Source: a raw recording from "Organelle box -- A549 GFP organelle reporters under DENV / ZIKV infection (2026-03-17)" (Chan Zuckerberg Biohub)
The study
Live human A549 lung adenocarcinoma cells, each well carrying one GFP-tagged organelle marker, were imaged in 3D every 6 h on a spinning-disk confocal in two uninfected wells, one Dengue virus well and one Zika virus well per marker.

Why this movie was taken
It is one of 8 fields filmed with this marker in the Zika virus well (D1), part of a systematic collection; it was not chosen for what it shows. Comparison movies cover Dengue virus (C1) and uninfected controls (A1, B1). Left panel: GFP-tagged NPM1, a nucleolus marker, as a maximum projection that may not span the cells' whole depth; gamma 0.7, fixed contrast, brightest parts can saturate. Right panel: label-free phase of the same field, one plane. 0.353 µm per pixel. Five frames, at 0, 6, 12, 18 and 24 h after the first frame; filming began a few hours after virus was added, dose not given. No channel reports which cells are infected. Cells can move, divide or detach unseen between frames. No correction for bleaching, drift or focus was added. Fields of one well may overlap and are not independent replicates.

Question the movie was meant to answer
In a well given Zika virus, do the NPM1 signal, the nuclei and the cells' appearance in phase change over 24 h, and if so how and in which cells?

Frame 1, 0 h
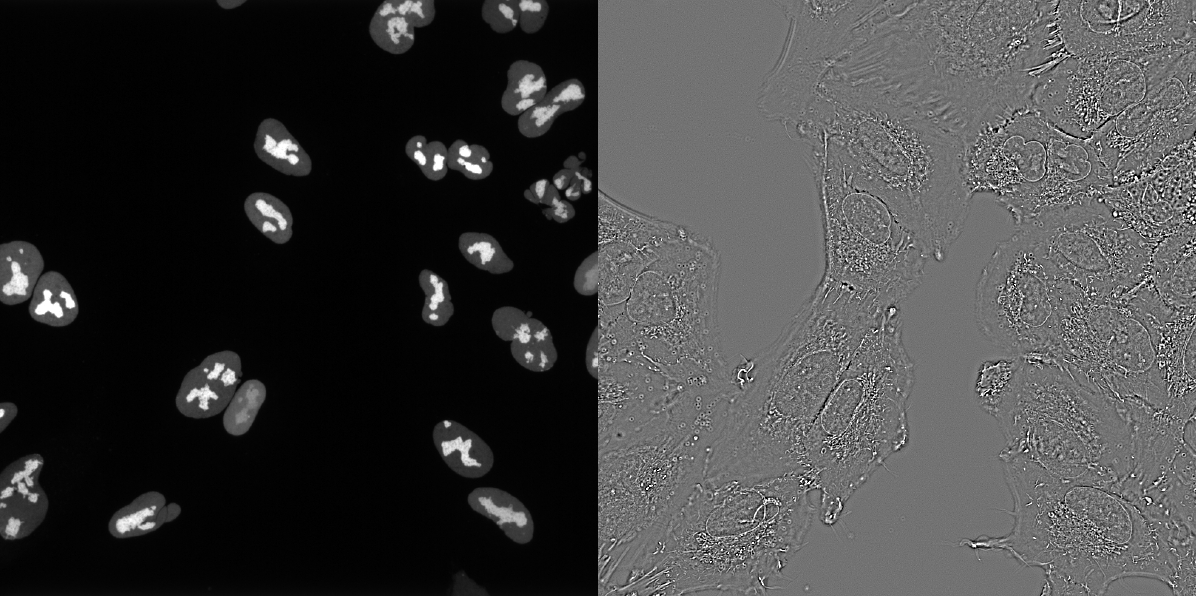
These A549 cells are using their nucleoli to make ribosomes. NPM1 forms pentamers that bind RNA and help hold together the nucleolus's outer granular component, where pre-ribosomal particles mature. It exchanges with a dilute nucleoplasmic pool, so the contrast between nucleolus and nucleoplasm reports how well that compartment is holding its NPM1. In other work, blocking rRNA synthesis rounds nucleoli up or releases NPM1 into the nucleoplasm. Zika virus replicates its RNA on ER membranes in the cytoplasm, but flavivirus capsid protein can enter nuclei and nucleoli, so the experiment can ask whether infection, or the stress it causes, reaches ribosome production.

A few hours after virus addition, most nuclei hold NPM1 in large, irregular, branched nucleoli above a faint nucleoplasm, consistent with active ribosome synthesis. Cells already differ: one nucleus, paired with a large neighbour, shows weak contrast between nucleoli and a relatively bright nucleoplasm, perhaps from stress or cell-cycle stage. Several nuclei are lobed or carry small buds, and one cluster near the crowded side is split into many pieces. Such defects are common in aneuploid cancer lines and cannot be assigned to Zika here. In phase, most cells are flat and spread, with granular perinuclear cytoplasm and no widespread rounding or detachment.

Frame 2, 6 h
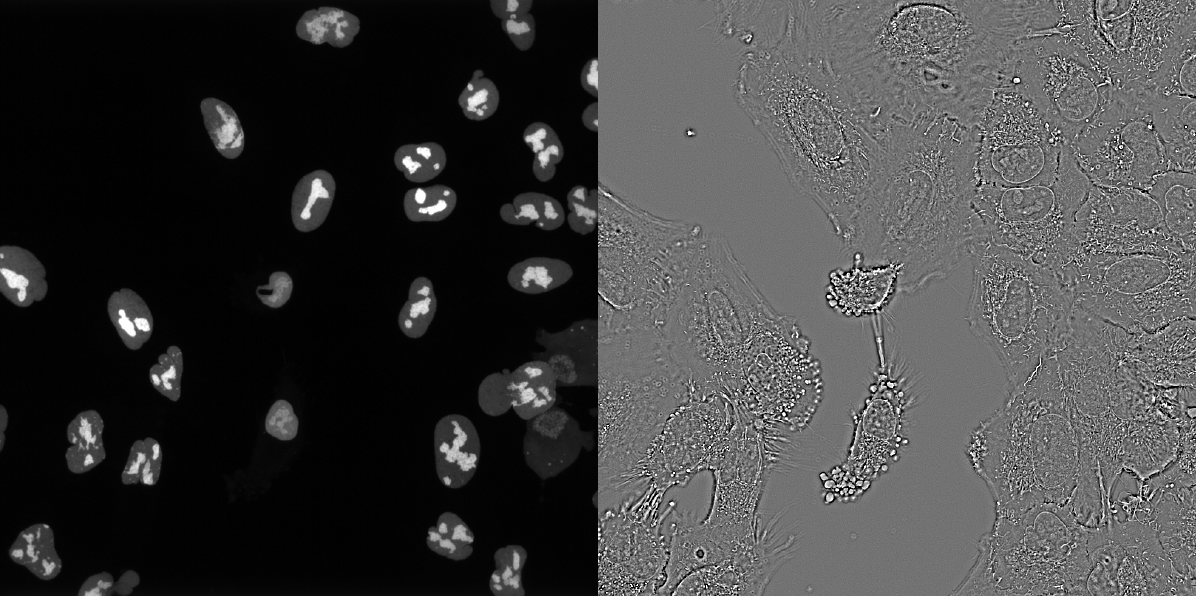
Two cells in the gap between the sheets have pulled in and blebbed, while most neighbours keep their nucleolar organisation. The two are still joined by a thin strand, and both nuclei hold weak NPM1 contrast over a brighter nucleoplasm. They are probably sisters. At 0 h one low-contrast nucleus of about 190 µm² lay at this free edge; now two of about 100 and 130 µm² together carry a similar total of NPM1, and both cell bodies keep a little NPM1 in the cytoplasm, as after a recent division. No division was seen, so a second cell moving in remains possible. Death is not shown: both nuclei are intact, one merely notched around an NPM1-free hole, and uninfected wells also contain retracted, blebbing cells with low-contrast nuclei. A third, blebbing cell at the left sheet's edge still holds NPM1 in distinct nucleoli, so blebbing and nucleolar loss need not coincide.

At the right, two neighbouring cell bodies each hold a ring of grainy NPM1 in faintly labelled cytoplasm, about 17 µm apart. They are probably one late division or two mitoses, since nucleoli disassemble in mitosis and NPM1 coats the chromosomes [PMC4032110].

Neither the low contrast nor the blebbing points to Zika by itself.

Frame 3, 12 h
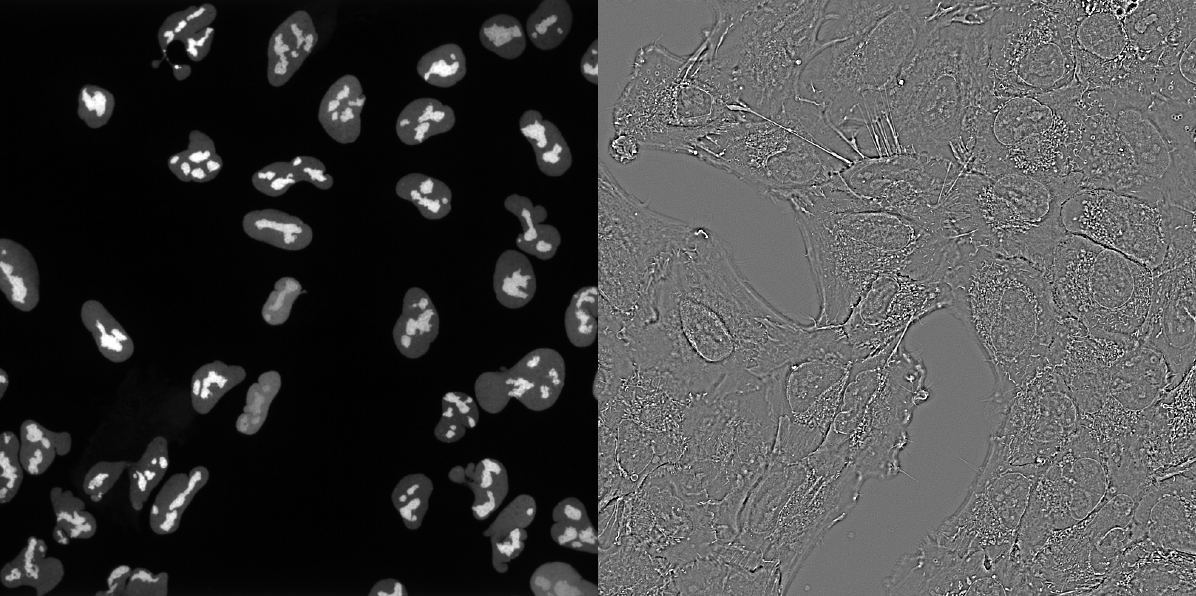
The cells are closing the gap, and the two retracted cells have probably re-spread. Two nuclei with the same weak NPM1 contrast lie near the earlier positions, now in spread cells, one joining the sheets and the other at the left sheet's edge with only a few blebs left. Their nuclei have enlarged by about half, to some 150 and 195 µm², as daughter nuclei do after division. Nucleoplasmic NPM1 is still nearly twice the usual level around dim but recognisable nucleoli, so condensation alone does not explain it. Weaker NPM1 retention is possible, but similar nuclei occur in uninfected wells.

Most other nuclei keep bright, branched nucleoli, though one at the bottom edge also has low contrast. At the lower left, two nuclei are joined by a thin NPM1-containing bridge beside faintly labelled cytoplasm: probably a division has just ended with nuclei, and perhaps chromosomes, incompletely separated. At the top, one nucleus with small side pieces curves around a round NPM1-free space that looks granular rather than clear in phase, so an indentation by cytoplasm is likelier than a vacuole. The grainy mitotic patches are gone, consistent with mitotic exit, but their daughters cannot be identified. More nuclei occupy the field, through migration, division or both.

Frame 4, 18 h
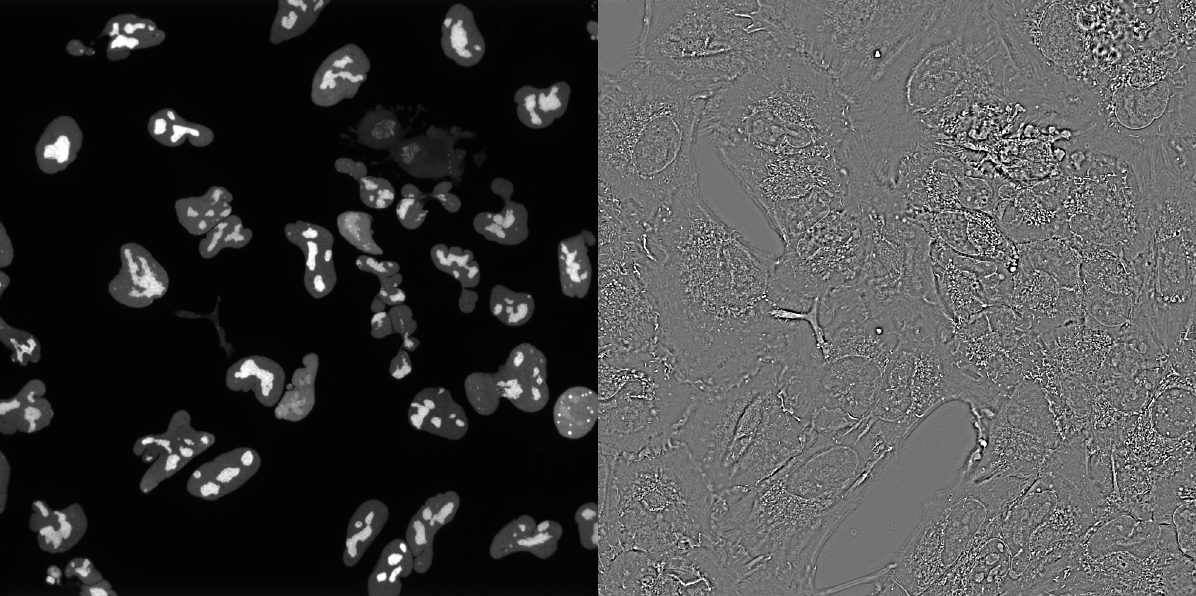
Many nuclei are becoming lobed, budded or split, although most still hold bright nucleoli. The lower low-contrast nucleus remains beside its neighbour, little larger but with deep lobes and buds where it was a smooth oval at 6 h; no division of this cell was seen. At the lower left, a star-shaped nucleus lies beside the same elongated neighbour, and near the upper right a chain of small, deeply lobed nuclear pieces has come into view. Narrow lobes and fragments now make up about 12% of nuclear area, against 6% at 0 h and 3–6% in three uninfected fields. Failed division could explain some of this. Deformation by perinuclear viral compartments could too: Zika gathers the ER into one beside the nucleus, often denting it, by 24 h in other human cells [PMC8699624]. Crowding may also contribute.

Above the chain, two neighbouring blebbing bodies hold grainy, strand-like NPM1 in faintly labelled cytoplasm, so they are probably in mitosis or finishing it; death is less likely. A round nucleus at the right edge holds small bright NPM1 spots in a nucleoplasm about twice the usual brightness, perhaps from nucleolar stress or reassembly. A second weak-contrast nucleus is crescent-shaped, its identity uncertain.

One upper-right cell has large, vacuole-like cytoplasmic bodies in phase beside nuclei with normal nucleoli. Zika produces ER-derived vacuoles in other work [PMC6971992], but infection is unproven. A branched, NPM1-faint strip without a nucleus is probably a cell remnant.

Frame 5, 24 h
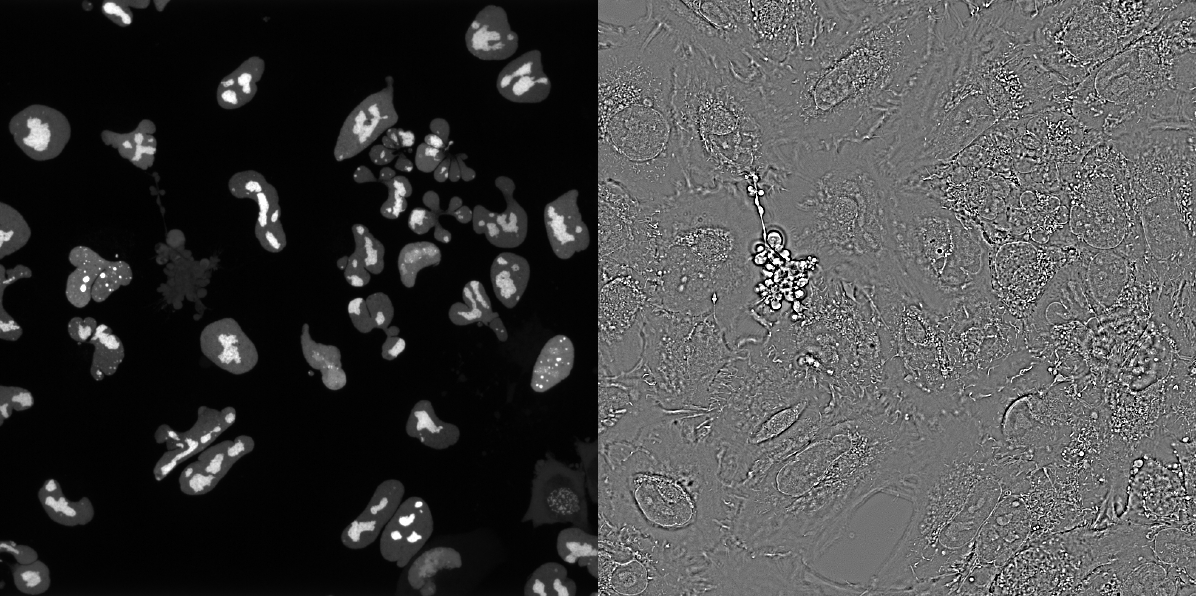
Nuclear lobing has spread further, while most cells still hold NPM1 in large nucleoli. Where the two blebbing cells lay at 18 h, spread cells now contain two clusters of small petal-like nuclear pieces, most with nucleoli. This favours mitotic exit over death, probably with chromosomes or envelopes separated faultily; the older chain is still recognisable below, so they are unlikely to be parts of it. Elsewhere, lobed nuclei occupy several parts of the sheet, and narrow lobes and fragments reach about 15% of nuclear area, against 4–6% in three uninfected fields. A new grainy NPM1 patch in a retracted cell at the lower right suggests another mitosis.

At the left, a retracted, blebbing body holds only diffuse NPM1 and no visible nucleus; it is probably a dying cell or anucleate fragment, perhaps formed from the faint strip, now gone. Beside it, two apposed nuclear lobes carry many round NPM1 foci. Together they are larger than a typical nucleus, so rRNA-synthesis stress is at least as likely as reassembly after mitosis. The spotted nucleus at the right probably persists from 18 h, with its nucleoplasm still twice as bright as usual, making lasting stress likelier; coarse, vacuole-like bodies crowd its cytoplasm.

The gaps have nearly closed, so there is no widespread cell loss. Low contrast and mitosis also occur in uninfected wells; extensive lobing is the change that stands out here, but no marker ties it to infected cells.

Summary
Nucleoli form around rDNA, where NPM1 helps organise the outer layer in which ribosomal particles mature. NPM1 exchanges with the nucleoplasm, so its distribution reports nucleolar state. From 0 to 24 h, most of these A549 cells keep bright, branched nucleoli, consistent with continued ribosome production. One low-contrast nucleus at 0 h is followed at 6 h by two smaller ones in retracted, blebbing cells joined by a strand, probably sisters; both cells seem to re-spread by 12 h, and nuclei like these persist to 24 h, though tracking is insecure. Other cells are probably dividing at 6, 18 and 24 h, when NPM1 leaves nucleoli for grainy patches on chromosomes. A bridged pair of nuclei at 12 h, and clusters of petal-like nuclei at 24 h where two mitotic cells lay at 18 h, suggest faulty division. From 18 h nuclei across the sheet become more lobed and fragmented. A spotted nucleus appears at 18 h and probably persists. One blebbing body without a visible nucleus at 24 h may be dying. Cells meanwhile nearly close the gaps.

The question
Yes, with nuclear shape the clearest change, but the movie cannot say whether Zika caused it. Narrow lobes and fragments rise from about 6% of nuclear area at 0 h to 12% at 18 h and 15% at 24 h. A second field of the same well rises from 4% to 14%, while three fields from two uninfected wells stay at 4–6% at 24 h and one Dengue field shows no clear trend. About half the whole nuclei have irregular outlines at 24 h in both Zika fields, against 6 of 63 in the uninfected fields. The Zika fields are more crowded, touching nuclei blur such counts, and this is one virus well. The NPM1 pattern changes only in a minority. Low-contrast nuclei are present from 0 h and are also found in uninfected wells, as are blebbing and mitosis; nuclei with small round spots in a bright nucleoplasm appear at 18–24 h. Phase shows no widespread rounding or loss, one cell with vacuole-like bodies at 18 h and another, spotted cell with them at 24 h. No channel marks infected cells.

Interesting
1. Nuclei deform while nucleoli persist. The lower low-contrast nucleus is a smooth oval at 6 h and deeply lobed by 18 h, and no division of it was seen. Zika replication compartments dent nuclei in other human cells [PMC8699624], and in A549 cells they cluster at the microtubule-organising centre [PMC13288479]; faulty mitosis and crowding are alternatives. The rise is fairly secure, its cause unknown. Filming an ER marker with DNA every 10 minutes, then staining for viral envelope protein, would separate these.

2. A round nucleus at the right holds small NPM1 spots at 18 h, and a similar one does at 24 h, both with about twice the usual nucleoplasmic NPM1. Early daughter nuclei in an uninfected well instead show irregular grainy patches, sometimes with NPM1 in the cytoplasm, so inhibited rRNA synthesis is possible. The pattern is clear, its persistence only probable. Fixed-cell staining for fibrillarin, RNA polymerase I, viral envelope protein and DNA would help.

3. Nuclear pieces inherit nucleoli unequally. Most small fragments at 18–24 h hold NPM1 bodies, yet a rounded lobe on one large nucleus lacks large ones from 0 to 18 h, gaining only fine specks at 18 h. It may lack active rDNA after missegregation. Because it was there at 0 h, it predates the later lobing. The cause is speculative. rDNA FISH, with a DNA marker filmed through mitosis, would test it.

